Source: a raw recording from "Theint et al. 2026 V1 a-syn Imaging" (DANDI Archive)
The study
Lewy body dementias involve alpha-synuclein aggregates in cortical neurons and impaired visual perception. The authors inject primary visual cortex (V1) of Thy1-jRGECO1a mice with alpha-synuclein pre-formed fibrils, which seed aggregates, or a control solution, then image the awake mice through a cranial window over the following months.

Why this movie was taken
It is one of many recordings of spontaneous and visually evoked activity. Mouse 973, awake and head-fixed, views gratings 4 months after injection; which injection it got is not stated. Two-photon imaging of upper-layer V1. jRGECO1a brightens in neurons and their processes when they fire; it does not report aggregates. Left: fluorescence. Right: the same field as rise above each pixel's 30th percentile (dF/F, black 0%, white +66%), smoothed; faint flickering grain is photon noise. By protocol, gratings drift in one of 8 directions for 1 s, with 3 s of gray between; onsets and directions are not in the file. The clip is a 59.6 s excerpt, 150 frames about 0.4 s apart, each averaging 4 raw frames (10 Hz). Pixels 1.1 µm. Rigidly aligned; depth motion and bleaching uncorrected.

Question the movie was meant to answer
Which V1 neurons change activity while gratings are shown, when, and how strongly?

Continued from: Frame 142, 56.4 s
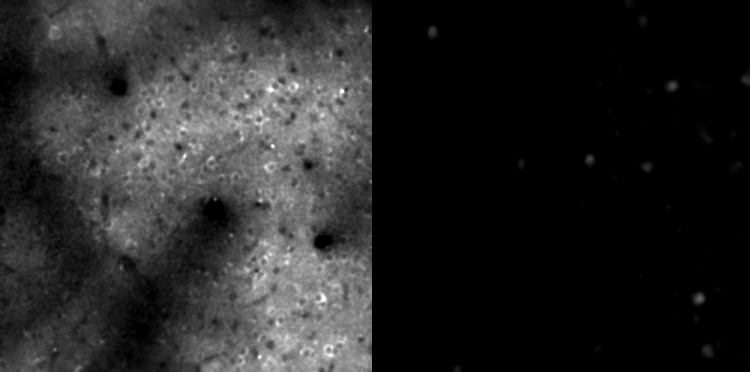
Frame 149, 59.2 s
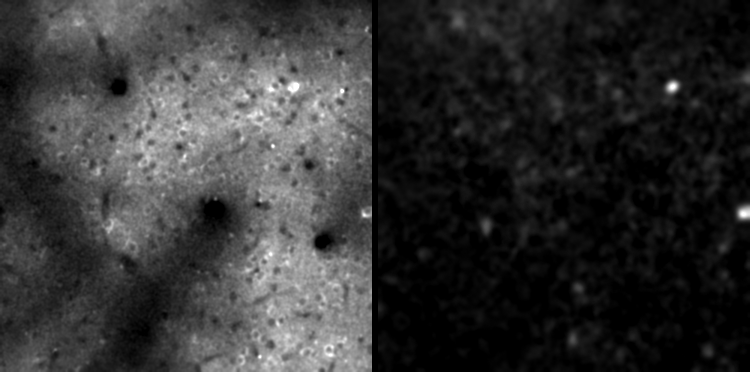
Firing returns to the upper-right patch, passes to the left of the cell-rich region, then reaches the right edge. As the lower-right neurons fade, an upper-right soma climbs from modest brightness at 56.4 s to near the top of the range at 57.6 s. Its rise begins in the neuropil trough, supporting repeated spiking. It fades by 58.4 s as neuropil holds up, yet peaks again at 59.2 s, so it probably bursts twice.

The left burst cell, weakly raised at 57.6 s, peaks at 58.0 s with two somata near the bottom edge, while its upper partner hardly rises. This is 8 s after its 50.0 s burst. Through the minute its peaks near 18, 22, 26.4, 30, 38, 42, 50 and 58 s all keep within half a second of one 4 s timetable, though their strength varies. So regular a series makes grating drive the likely cause, with varying direction a plausible reason for the varying strength; onset times would be needed to prove it.

The right-edge soma rises from baseline to near the top within 0.4 s at 59.2 s, favouring a burst. The neuropil trough at 58.8 s follows the left cell's peak by 0.8 s, as at 18.8, 30.8 and 50.8 s, whereas that at 56.4 s came on its own.

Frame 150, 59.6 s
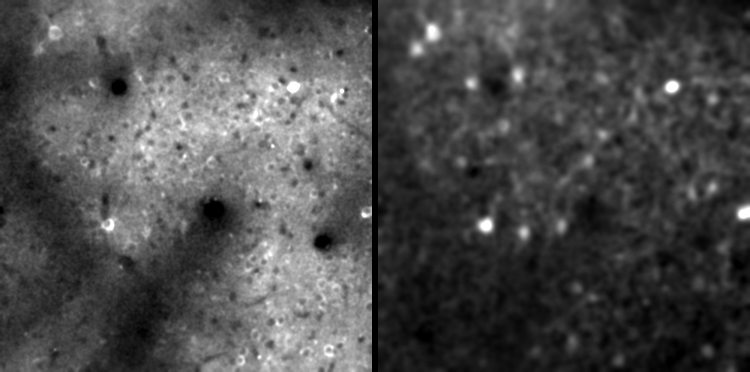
A scattered group in the left half of the field joins the two neurons already active, as neuropil reaches its highest level of the minute. A soma well below the left burst cell, weakly raised at 59.2 s, reaches the top of the range, and the soma of 28.8 s, just right of the upper vessel, rises from near baseline. Others appear left of that vessel, left of the central vessel and near the upper-left edge. The 18.0 s pair does not take part: the left cell's place is dark and the upper cell is only slightly raised.

So many cells rising within 0.4 s, with the field brightening by about 11%, suggest a volley of shared input. Static bright spots do not brighten, so most of the rise is probably calcium. Still, fine structure departs most from its average here and some nuclear rings emerge only now, so a slight depth change may add to it, especially for the upper-left soma. The upper-right and right-edge somata stay bright, supporting real bursts there.

This rise comes about 1.6 s after the left cell's 58.0 s peak, away from the pair's turn in the 4 s cycle, and recruits different cells. A spontaneous or arousal-linked event is therefore more plausible here than the usual grating response.

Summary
Upper-layer V1 neurons sum thalamic and local input; spiking opens calcium channels, and jRGECO1a reports the calcium, halving within 0.1–0.2 s once firing stops in anaesthetised mice of these lines [PMC6181368]. Through the minute, firing stayed sparse and kept changing hands, with small groups rising and fading over about a second. Two widely separated somata rose together on a 4 s timetable: strongly near 18, 30 and 50 s, more weakly near 10, 14, 22, 26 and 42 s, hardly at all near 34, 46 and 54 s. The left one also fired almost alone near 6, 38 and 58 s. Neuropil rose about 5% on average with them and dipped as much below its mean about a second later, with further swings off the rhythm, such as the trough at 56.4 s and the rise at 59.6 s, when other cells fired and the pair did not. From the brightest to the darkest frames neuropil lost about 15% while static bright spots lost about 3%, so the swings are mostly shared calcium activity, with at most a small part from movement, blood or depth.

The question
The movie largely answers which neurons follow the gratings and how regularly, but not their tuning. About 18 of 56 clearly active somata keep a 4 s rhythm, the protocol's cycle, and 16 of them peak at the same moment of it, within 0.4 s. The same measure finds none in two black-screen recordings, one from this mouse, and many in three other grating recordings. Grating drive is therefore well supported, although onsets and directions are not in the file, so latency and direction preference cannot be read. Other strong bursts, such as those at 43.2 and 44.0 s, show no such rhythm and are probably spontaneous or state-linked. Several somata reach the top of the range, so rises of at least about 66% are shown, but peaks are clipped. One animal of unknown injection says nothing about alpha-synuclein's effect.

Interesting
1. The pair shares a timetable but not strength: both are strong at 18, 30 and 50 s, only the left at 6, 38 and 58 s. Different direction tuning is the simplest guess; arousal or adaptation could also scale each response. Two other somata, above the central vessel and beside the right-hand one, tend to peak about a second before the pair's turn, on less secure evidence. Traces sorted by direction and aligned to onset and offset, with pupil size, would separate these.

2. Neuropil often falls well below its mean just after the response (2.8, 11.2, 15.2, 19.2, 27.2, 31.2, 35.2, 47.2, 51.2 s). That it is mostly a calcium signal is likely; why is a guess, perhaps inhibition, withdrawal of input at grating offset, or a change of state. In other work blood flow also lowers two-photon signal on grating onset [PMC12119086], but it should dim the static spots too. Recording interneurons, a calcium-insensitive fluorophore and face videos would test this.

3. Small bright spots near the upper-right cells and elsewhere keep their places and brightness while rings and somata change. In other work jRGECO1a accumulates in lysosomes marked by LAMP-1 [PMC4846379], also in these Thy1 lines [PMC6181368]; lipofuscin is another possibility. That they are not activity is likely; their identity is a guess. LAMP-1 staining and spectral imaging could tell, and counts could be compared between injections.

